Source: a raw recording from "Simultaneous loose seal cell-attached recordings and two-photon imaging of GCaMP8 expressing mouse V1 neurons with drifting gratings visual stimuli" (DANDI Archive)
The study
The authors compare green calcium sensors (jGCaMP8s/m/f, jGCaMP7f, XCaMP-Gf) expressed by AAV in layer 2/3 neurons of mouse primary visual cortex, to learn how quickly and sensitively fluorescence reports action potentials. Two-photon imaging is combined with loose-seal recording of one neuron.

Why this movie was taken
It is one recording for jGCaMP8m, in a lightly anaesthetised male mouse, logged depth 103 µm. The sensor brightens as calcium rises in cell bodies and neuropil. Top panel: fluorescence. Bottom panel: dF/F in the same field against each pixel's 25th percentile in this clip, black -13.7% to white +104.4%. The recorded pyramidal neuron is about 22% from the left and 72% from the top of each panel; no spike times are listed for this clip. Raw 122 Hz frames are averaged 30 to one (about 0.25 s), so fast events are blurred. Pixels 0.39 µm; 0 to 59.52 s; motion-corrected by the authors, bleaching uncorrected. Full-field gratings (1 Hz) last 2 s, starting every 4 s from 1.7 s: 225, 225, 90, 225, 90, 0, 270, 270, 180, 270, 180, 135, 225, 270, 315°.

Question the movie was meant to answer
Do fluorescence changes occur in cell bodies or neuropil, where and when, and do they relate to the gratings or their direction?

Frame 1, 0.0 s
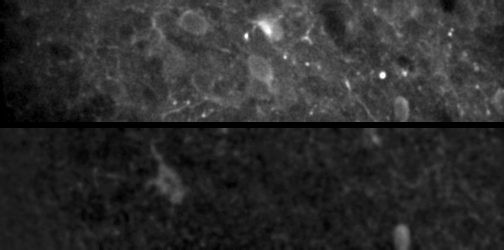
This is upper layer 2/3 of mouse visual cortex: pyramidal cells and interneurons embedded in neuropil, a mesh of dendrites and axons. When a neuron spikes, voltage-gated channels let calcium into its soma and dendrites; jGCaMP8m binds it and brightens, then dims as pumps and buffers clear it. Neuropil signal pools calcium in many fine processes, partly from inputs arriving from elsewhere. Many V1 neurons are known to prefer particular orientations or directions, so the drifting gratings presented here may recruit different cells.

Several somata appear as rings around darker nuclei, as expected for a sensor largely kept out of the nucleus; the recorded pyramidal cell is one of the fainter ones. Dark gaps are probably vessels or unlabelled cells.

No grating is up, but the tissue is not silent. One neuron left of centre has raised calcium in its soma and a process extending from it, and an oval soma at the lower edge is also elevated, so both probably spiked at or before the clip's start. Spontaneous firing is likely, but the clip begins partway through a longer recording: if gratings were already running every 4 s, one would have ended about 0.3 s earlier. The recorded cell and most neuropil sit near baseline. The brightest soma shows little dF/F, so its brightness more likely reflects strong expression or persistently high calcium than a fresh transient.

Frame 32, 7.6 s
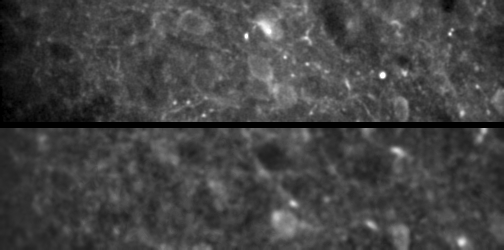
By 7.6 s, late in the second 225° grating, calcium has risen across the whole neuropil, so many dendrites and axons are probably carrying synchronous input. The rise starts around 7.1 s, 1.4 s into the grating. Several small processes or boutons stand out, and a soma just below the central neuron has brightened strongly; the oval soma at the lower edge has risen again. The brightest soma and a ring-shaped cell lag behind their surroundings, so not every cell joins.

Before this, only single cells were active. The opening transient faded at once, and the recorded pyramidal cell then fired: calcium filled its cytoplasm around the nucleus from 0.5 s, reached nearly 50% dF/F at 0.7 s and was almost gone by 1.5 s, probably after a short burst. A faint thin process leading toward it lit at the same time, probably its dendrite. No grating was up, so this was spontaneous or a delayed response. A soma at the right edge became active at 3.0 to 3.4 s, late in the first 225° grating, and again at 6.1 to 7.1 s in the second, which hints at visual drive. At 6.4 s a process above the recorded cell was also active.

Neuropil rose only weakly in the first presentation, at 3.4 to 3.7 s. The same direction thus gave very different amplitudes, so direction alone does not explain the large rise; a network upswing under light anaesthesia, perhaps added to visual input, is possible.

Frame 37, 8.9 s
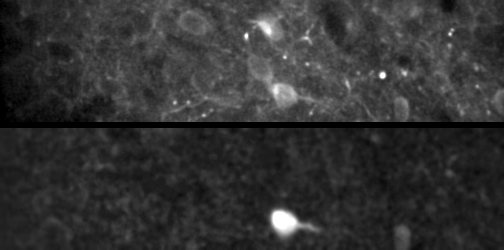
The network upswing subsides, but one neuron goes on firing strongly. The neuropil signal loses about two thirds of its height within half a second, close to the end of the second grating at 7.7 s, so much of the shared input has probably stopped; it stays a little above its earlier quiet level. Meanwhile the soma below the central neuron climbs at 7.9 s, fades by 8.4 s, then rises again to beyond the dF/F ceiling at 8.9 s, with calcium also filling a process that leaves its right side. Two separate bouts of spiking, the second stronger, would explain this: jGCaMP8m is fast enough for the signal to drop between them. The process is probably a proximal dendrite invaded by those spikes.

The second bout falls in the gap between gratings, so it is more likely spontaneous, or a delayed response, than direct drive by the stimulus. Its neighbours do not follow. A few processes at the far right brighten only briefly at 8.4 s, the oval soma stays modestly raised, and the recorded cell remains quiet.

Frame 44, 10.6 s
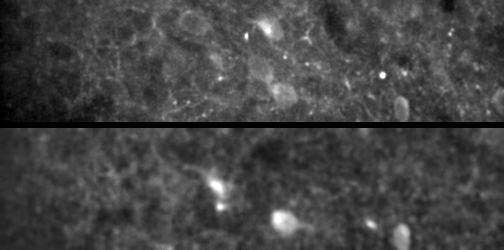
The neuron below the central cell stops its burst and clears its calcium, then several structures become active during the third grating (90°, on from 9.7 s). Its soma stays above the dF/F ceiling until 9.1 s and is much dimmer by 9.8 s, with its dendrite signal gone, so pumps and buffers outpace any remaining spiking. At 10.3 s it rises again alongside the oval soma and a small compartment left of centre with a thin process and a bright spot below it, probably a dendrite or the edge of a soma. Neuropil also rises, by 10.6 s about as strongly as at 7.6 s, and the recorded cell shows no clear transient.

The onset, about half a second into the grating, fits visual drive or another spontaneous upswing; one presentation cannot separate them. Bright beads on axons keep almost the same contrast against their surroundings while this happens, so a focal shift explains little of it. The brightest soma seems to darken only because the tissue around it gains more calcium.

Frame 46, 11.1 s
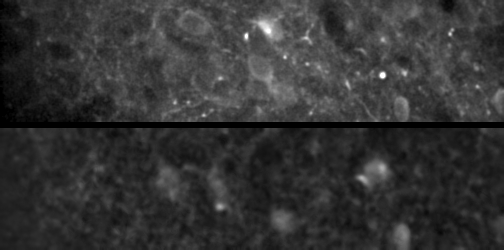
Activity passes from one group of cells to another while the 90° grating is still on. The soma below the central neuron drops from near the dF/F ceiling to about half by 10.8 s and a modest level by 11.1 s. The compartment left of centre also fades, though the spot beneath it peaks at 10.8 s before dimming, so it may belong to a different process. Meanwhile the neuron left of centre that was active at the start of the clip brightens again, with its tapering process, at 10.8 s and largely subsides by 11.1 s. On the right, a soma with a bright spot lights up at 10.8 s and stays raised, joined by a short curved process at 11.1 s. The oval soma remains elevated and the recorded cell shows no clear transient.

Neuropil dims despite the continuing stimulus, so shared input is probably waning. The staggering could reflect cells preferring different phases of the 1 Hz grating, or spontaneous firing.

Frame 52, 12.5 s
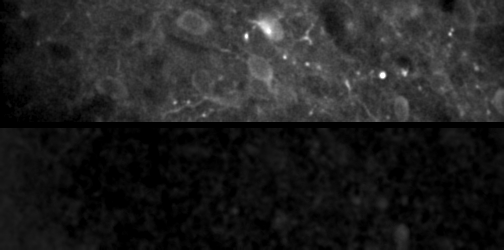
The local network falls quiet after the 90° grating ends at 11.7 s, but not in one step. The soma on the right and its curved process lose most of their signal by 11.3 s, with the grating still on, so that cell probably stopped spiking. The soma below the central neuron fades more gradually. The oval soma, which had been highest at 10.6 s, dips by 11.3 s, climbs a second time at 11.6 to 11.8 s and declines only after offset; jGCaMP8m clears too quickly for one early burst to explain this, so it probably fired again. Its earlier activity outside gratings argues against purely visual drive.

Around offset, a weaker, patchy neuropil rise appears at 11.8 s, followed at 12.1 s by thin processes near the lower edge, one branching beside the oval soma. These could be dendrites carrying an offset response or spontaneous input, or processes briefly entering focus. By 12.5 s almost everything is at or below baseline, and the recorded cell has shown no clear transient.

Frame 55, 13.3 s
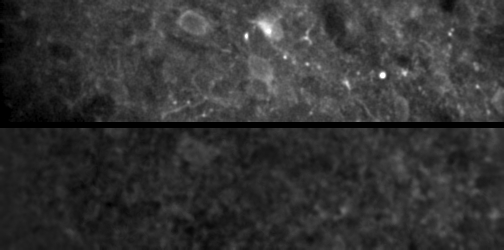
Activity returns broadly but weakly in the neuropil, and without a stimulus. The tissue is at its quietest at 12.5 s, and the oval soma's leftover signal sinks almost into its surroundings by 12.8 s. Then at 13.0 s a diffuse rise appears across most of the neuropil and strengthens slightly by 13.3 s, more clearly on the right. This is more than a second after the 90° grating ended and about 0.4 s before the next one, so neither onset nor an immediate offset response explains it. Spontaneous synchronous input to many dendrites and axons is more likely. In anaesthetised mice, neuropil calcium is known to follow Up and Down states [PMC9950142], so an ongoing network rhythm could produce such rises, alongside any grating-driven ones.

Few cells visibly join: the ring-shaped soma at upper left rises modestly at 13.3 s, while the recorded cell and the soma below the central neuron show no clear transient. The input may be mostly subthreshold for them.

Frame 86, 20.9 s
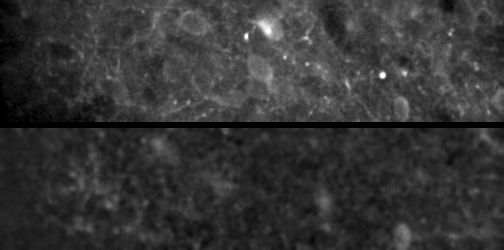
The network now shows both shared input during gratings and sparse single-cell firing between them. Neuropil is still quiet at 14.5 s in the third 225° grating, but at 14.8 s, about 1.1 s after onset, it rises across the field as strongly as at 7.6 s. The soma below the central neuron bursts past the dF/F ceiling at 14.8 to 15.0 s, filling its process, and the oval soma climbs. Two of three 225° presentations have therefore brought a strong rise and the first a weak one, which fits visual drive of variable gain. By 15.7 s the burst is decaying.

In the gap a bead beside the central neuron flares at 16.0 s, and an irregular structure at the lower edge, probably a soma with dendrites, brightens at 16.7 to 17.2 s. Neuropil rises then too, before the next grating, so part of the shared input is independent of it.

The oval soma rises during the second 90° grating and stays high at 20.9 s, 1.2 s after offset. It also rose with 225°, so it is not selective for 90°. A round soma on the right, with a bright spot, flares at 19.7 s and has mostly cleared a quarter-second later, so it probably fired a brief burst; a patch right of the central neuron follows at 20.4 to 20.7 s. The recorded soma shows no clear transient.

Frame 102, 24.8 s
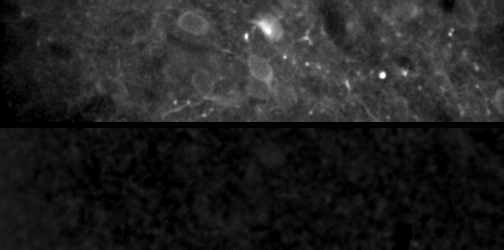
The network cycles twice between shared activity and quiet around the 0° grating (21.7 to 23.7 s). Before onset, the oval soma has lost nearly all the signal it carried at 20.9 s, so its spiking has probably stopped. Neuropil rises weakly at 22.1 s, together with a diffuse, soma-sized patch between the upper-left ring-shaped cell and the centre, where a compartment lit during the first 90° grating; it is probably an out-of-focus neuron. Both are gone by 22.6 s with the stimulus still on. One bead on the axon beside the central neuron then brightens from 22.9 s and peaks at 23.4 s.

At 23.4 s, late in the grating, neuropil rises more strongly across the field, and a thin process running toward the patch lights up, probably its dendrite. By 23.6 s the rise is fading, with the patch still bright and a small compartment at lower right flashing.

By 24.8 s the tissue is nearly silent. Late rises also occurred in the 225° gratings, so visual drive is plausible here, although similar rises occurred without gratings. The oval soma shows no clear transient during 0° and sinks to its lowest level afterwards. Bright beads near it keep their contrast, so this is more likely a real fall in calcium than a focal shift. The recorded cell shows no clear somatic transient.

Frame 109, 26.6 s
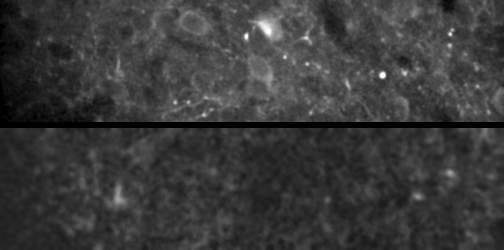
The network stays quiet through the gap, then wakes patchily once the first 270° grating begins at 25.7 s. Neuropil is near or below baseline at 25.6 s, and at 26.1 s a short process just above the recorded cell brightens, climbing through 26.3 and 26.6 s as its base widens. It could be a dendrite carrying calcium, but it is probably not the recorded cell's own: it stayed dim when that soma fired at 0.7 s, and now the soma stays quiet while it lights up.

By 26.6 s neuropil has risen weakly and broadly, mostly on the left and far right, with two small spots on the right, probably boutons or dendritic segments. Onset within about half a second fits visual drive, but spontaneous rises look similar.

Focus may contribute here: many bright beads gain contrast between 25.6 and 26.6 s. The oval soma, well below baseline until 26.1 s, rises and regains its rim from 26.3 s. Renewed firing during the grating fits its behaviour in most earlier ones, and beads near it change little, but some refocusing cannot be excluded.

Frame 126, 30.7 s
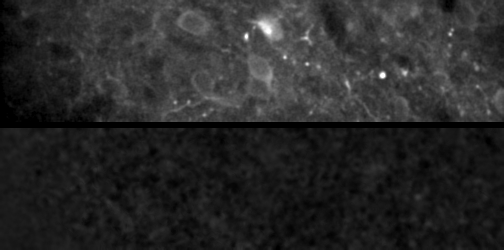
A neuron near the upper left edge fires what is probably a burst as the first 270° grating ends, then the network quietens. Its blurred body begins to brighten weakly at 27.5 to 27.8 s, around offset (27.7 s), and peaks at 28.0 s, with thick processes, probably dendrites carrying the same calcium. The processes are dark by 28.5 s and the body is fading by 29.0 s, so spiking stopped and calcium cleared. A late visual response, an offset response or spontaneous firing would fit. A small ring-shaped soma to its right rises at 27.8 s and another neighbour at 28.0 s. At 28.3 to 28.5 s a different soma, directly beneath the central neuron rather than the earlier burster beside it, rises weakly.

Earlier, the process above the recorded cell concentrates its signal at its base at 27.3 s, loses it by 28.3 s and returns faintly at 28.5 s, again without a somatic transient below it.

A broad neuropil rise at 29.5 s comes just before the second 270° grating (29.7 s), so it cannot be a response to it. Neuropil is dark again at 30.0 and 30.7 s, while the round soma on the right flashes at 30.5 s. The first 270° had a weak rise by 0.9 s, so this direction does not reliably drive an early one.

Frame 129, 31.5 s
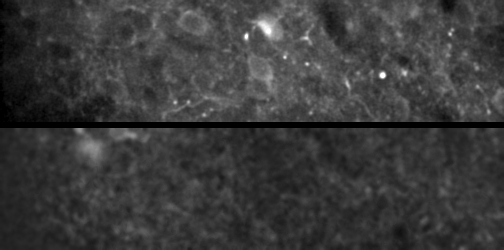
A neuron near the upper left edge, probably the one that burst at 28.0 s, becomes active again as shared input returns late in the second 270° grating. Its blurred body and a process running to the edge show no clear rise at 31.0 s, brighten at 31.2 s and strengthen by 31.5 s, as expected if spiking continues and calcium builds up. A flattened structure beside it, perhaps dendrites or the edge of another soma, rises in step.

This time the activity starts up to half a second before the grating ends, so an offset response cannot explain it and is a less likely explanation for the 28.0 s burst too. Firing late in both 270° presentations hints at a preference, but spontaneous spiking remains possible.

Neuropil climbs weakly and broadly from 31.0 s, so this presentation is not silent, just late, as in several earlier gratings. The recorded cell shows no clear transient; its rim seems to blur mainly because the neuropil around it brightens.

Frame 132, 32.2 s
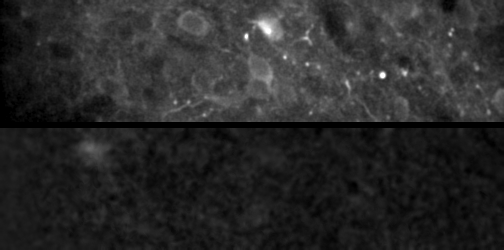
The neuron near the upper left edge keeps its calcium high through the end of the second 270° grating (31.7 s), then clears it as the network falls quiet. Its soma peaks around 31.7 s, when patchy signal also appears below and to its left, perhaps another dendrite. At 32.0 s the soma and the process to the edge are still bright while neuropil has already dimmed, so the cell probably outlasts the shared input by a spike or two, or its larger volume simply clears more slowly.

By 32.2 s the process and the flattened neighbour are dark and only a faint soma remains. The same order followed the 28.0 s burst; thin processes generally extrude calcium faster because they have more membrane per volume.

The quick end after offset fits visual drive at 270°, but does not exclude a spontaneous upswing. The recorded cell shows no clear transient.

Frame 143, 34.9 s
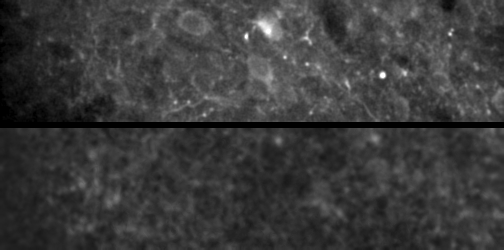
The network shows only weak spontaneous activity in the gap, then responds unevenly to the first 180° grating (on from 33.7 s). A small ring-shaped soma near the upper left brightens briefly at 32.7 s, probably from a few spontaneous spikes. Neuropil then rises modestly at 33.0 s, with no stimulus, together with one small bright spot near the lower edge. By 33.2 s tissue is at or below baseline and the upper-left-edge neuron's remaining signal is nearly gone.

At 33.9 s, about 0.2 s after onset, separate compartments flash together: two left of centre, one at the upper edge, and a wedge tapering into a process right of the central neuron. All are largely gone by 34.4 s, which fits a brief onset response or coincident spontaneous firing, although movement could briefly expose such structures.

Neuropil rises broadly only by 34.9 s, mostly on the left and far right, as the wedge weakly returns and the process above the recorded cell brightens. Shared input late in the grating is plausible, and matches the late timing in several earlier presentations. The recorded soma shows no clear transient.

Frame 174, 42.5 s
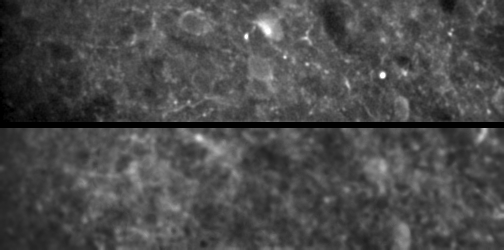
The network enters its longest raised state, with single-cell bursts riding on it. Neuropil climbs from 35.2 s, 1.5 s into the 180° grating, and apart from short dips stays raised to 42.5 s, in gratings and gaps alike. That persistence fits a shift in network state, with visual drive possibly added.

In the gap after 180°, cells fire in turn: the soma below the central neuron weakly at 35.7 s, then past most of the scale at 36.9 s; the ring-shaped cell at upper left and the round soma on the right at 37.1 s. Calcium in the ring-shaped cell fills the rim around its nucleus, so this is firing rather than focus. By 37.4 s all three are fading and neuropil dips.

Neuropil recovers during the third 270° grating and is strongest 0.4 s after its offset (40.1 s), especially on the left. It dips at 40.6 s, is back by 41.3 s before the second 180° grating begins, and rises again at 42.5 s, when a short streak, probably a dendrite, lights beside the ring-shaped cell. The round soma flares again at 41.6 s.

The oval soma is raised from 35.4 s onward, highest at 39.8 to 40.1 s. The process above the recorded cell is bright from 35.2 s, but the recorded soma follows its neuropil without a clear transient.

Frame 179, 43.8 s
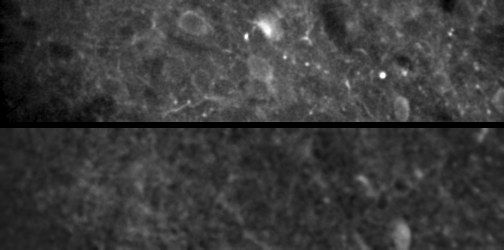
Shared input wanes while the second 180° grating is still on (41.7 to 43.7 s), but the oval soma stays active. Neuropil has already weakened by 42.8 s, lingers mainly on the left through 43.5 s, and by 43.8 s, just after offset, is at about half its 42.5 s level. During the first 180° grating it instead rose late, so the stimulus does not set a fixed time course on every trial, which fits a network rhythm at least partly independent of it.

The streak beside the ring-shaped cell is gone by 42.8 s, and one spot nearby flickers at 43.0 s, as does a long thin process on the left. These are probably brief calcium signals in dendrites or axons, or processes crossing focus. The round soma on the right loses the signal it still held at 42.5 s, so its firing has probably stopped. The oval soma dips slightly around 43.0 s, then strengthens by 43.5 to 43.8 s as neuropil falls, probably from renewed spiking. A short curved process on the right also brightens. The recorded cell shows no clear transient.

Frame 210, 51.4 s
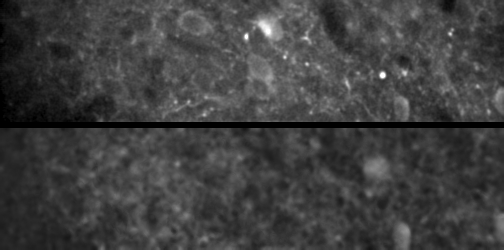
Single neurons fire in the gap, then broad input accompanies both the 135° (45.7 to 47.7 s) and fourth 225° (49.7 to 51.7 s) gratings. The round soma on the right fires at 44.5 s. At 45.3 s, before 135°, the neuron below the upper-left ring-shaped cell, active at the clip's start, bursts to the dF/F ceiling with processes at both ends, so it is plainly a neuron firing without a stimulus. It bursts again at 46.5 s.

During 135° neuropil rises as strongly as anywhere in the clip by 46.5 s, the round soma is active and the oval soma climbs to its highest level by 47.5 s. A blurred body at the far left, with a long process, lights at 47.5 s; it is not the cell that fired with 270°.

After near silence at 48.7 s, neuropil brightens from 49.9 s, most on the left. The round soma, with its bright spot, flares at 49.9 and 50.9 s, and the right-edge soma fires at 50.4 s, as it did in the first two 225° gratings but not clearly in the third. By 51.4 s input has eased and the oval soma has risen.

Neuropil rose strongly in the last three 225° gratings and weakly in the first, so ongoing network state probably scales visual drive. The recorded soma does not stand out from its neuropil.

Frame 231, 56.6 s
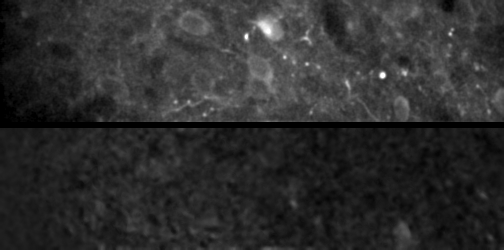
Shared input dies down while individual cells fire at their own times. Neuropil stays raised to the end of the 225° grating (51.7 s), then it and the round soma on the right dim by 52.1 s, but the oval soma stays high at 52.1 and 53.1 s, probably from continued spiking, then declines unevenly during the fourth 270° grating (53.7 to 55.7 s).

At 52.6 to 53.1 s, with no stimulus, neuropil on the left rises again. One bead beside the central neuron, which also flared at 16.0 and 23.4 s, brightens to the dF/F ceiling with a halo. A spot just below it flashes with it at 52.6 s only, while its neighbours along the axon do not. An axonal spike would usually reach several boutons, so this may be a dendrite crossing the plane, or local calcium. The bead flares more weakly at 56.1 s.

During 270°, neuropil is only modestly raised and the upper-left-edge neuron shows no clear response, as in the third 270°, which weakens its suggested preference. Instead the soma directly beneath the central neuron, the one that rose at 28.5 s, brightens around its nucleus at 55.6 s, which supports real cytosolic calcium, and clears by 56.6 s as the network falls nearly silent. The recorded cell shows no clear transient.

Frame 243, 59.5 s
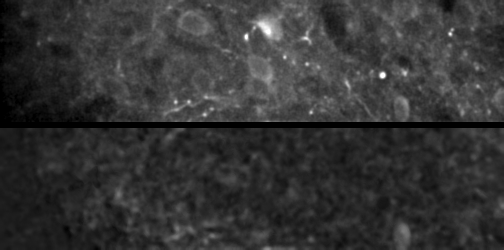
The neuron below the upper-left ring-shaped cell fires again, alone and probably spontaneously, before weak shared input returns during the 315° grating (57.7 to 59.7 s). At 57.1 s calcium fills its body and tapering processes, more weakly than at 45.3 and 46.5 s, and mostly clears within half a second. Two bursts outside gratings mean that its burst during 135° need not have been visual.

About 0.3 s after onset, the bead beside the central neuron flares to the dF/F ceiling with a halo while adjacent beads do not, much as at 52.9 s. Its residue lasts about a second, longer than a single spike should produce, so sustained local calcium or something crossing focus is likelier.

Neuropil rises broadly but modestly at 58.5 to 58.8 s and wanes by 59.0 s despite the grating. The oval soma rises to about 35% at the same time, dips and returns. The process above the recorded cell brightens late without a clear somatic transient.

Across the clip the gratings do leave a mark on average: neuropil and the oval soma are highest about 1.5 to 2 s after onset and lowest around the next onset. Single presentations vary widely, and direction preference is not established.

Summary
Neurons in superficial layer 2/3 let in calcium when they spike; jGCaMP8m brightens with it, then dims as pumps and buffers clear it. Neuropil pools this signal from many dendrites and axons. Two patterns were superimposed. Individual cells fired at their own times: the recorded pyramidal cell once, clearly, at 0.5 to 1.0 s; the soma below the central neuron at 7.6 to 9.3, 10.6, 14.8 and 36.9 s; an upper-left-edge neuron at 28.0 and 31.2 to 32.0 s; and one neuron left of centre at 0.0, 10.8, 45.3, 46.5 and 57.1 s. Across these, neuropil brightened broadly at 7.6, 10.6, 14.8 and 23.4 s, stayed raised from about 35 to 44 s (strongest at 40.1 and 42.5 s), and rose again at 46.5 and 50.2 s; it fell near silence at 12.5, 24.8 and 56.6 s. Shared rhythmic input under light anaesthesia and visual drive probably combine here. Bright beads kept nearly constant contrast, so focal shifts explain little of the broad rises.

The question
Largely answered for timing, not for direction. Changes occur in both cell bodies and neuropil. Averaged over the 15 gratings, neuropil is highest about 1.5 to 2 s after onset and lowest around the next onset, a swing of roughly 6 to 8 dF/F points; it was higher late in the grating than just before it in 13 of 15. The oval soma follows the same cycle more strongly (12 of 15). Four seconds, the grating interval, was also the best repeat period, so this is unlikely to be chance, although the link is loose: rises also came without a grating (13.3, 29.5, 52.6 s), and size varied greatly between repeats, as for 225° (weak at 3.4 s, strong at 7.6, 14.8 and 50.2 s). Direction tuning is not established. The right-edge soma fired in three of four 225° gratings (3.2, 6.4, 50.4 s), a hint only. Apparent preferences, 90° for the oval soma and 270° for the upper-left-edge neuron, did not hold. The recorded cell showed no clear response to any grating, though single spikes could be missed.

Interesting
First, the oval soma rose with most gratings of many directions, often outlasting neuropil (39.8, 47.5, 51.6 to 53.1 s). It could be a broadly tuned interneuron, as described for VIP cells in mouse V1 [PMC4460767], or a strongly driven pyramidal cell. I am fairly sure of the grating-locked signal, unsure of identity. Interneuron labelling with targeted recording would test this.

Second, the process above the recorded cell brightened repeatedly (26.6, 35.9, 53.6, 59.3 s) without a somatic transient, yet stayed dim when that soma fired at 0.7 s. It therefore probably belongs to another cell. My confidence is moderate. Filling the recorded cell with a second dye would decide.

Third, a bead beside the central neuron flared at 16.0, 23.4, 52.9, 56.1 and 58.0 s, usually without adjacent beads. This could be local calcium release, a crossing dendrite or refocusing. Confidence is low. Full-rate imaging with a calcium-insensitive reference label, then blocking internal stores, would separate these.

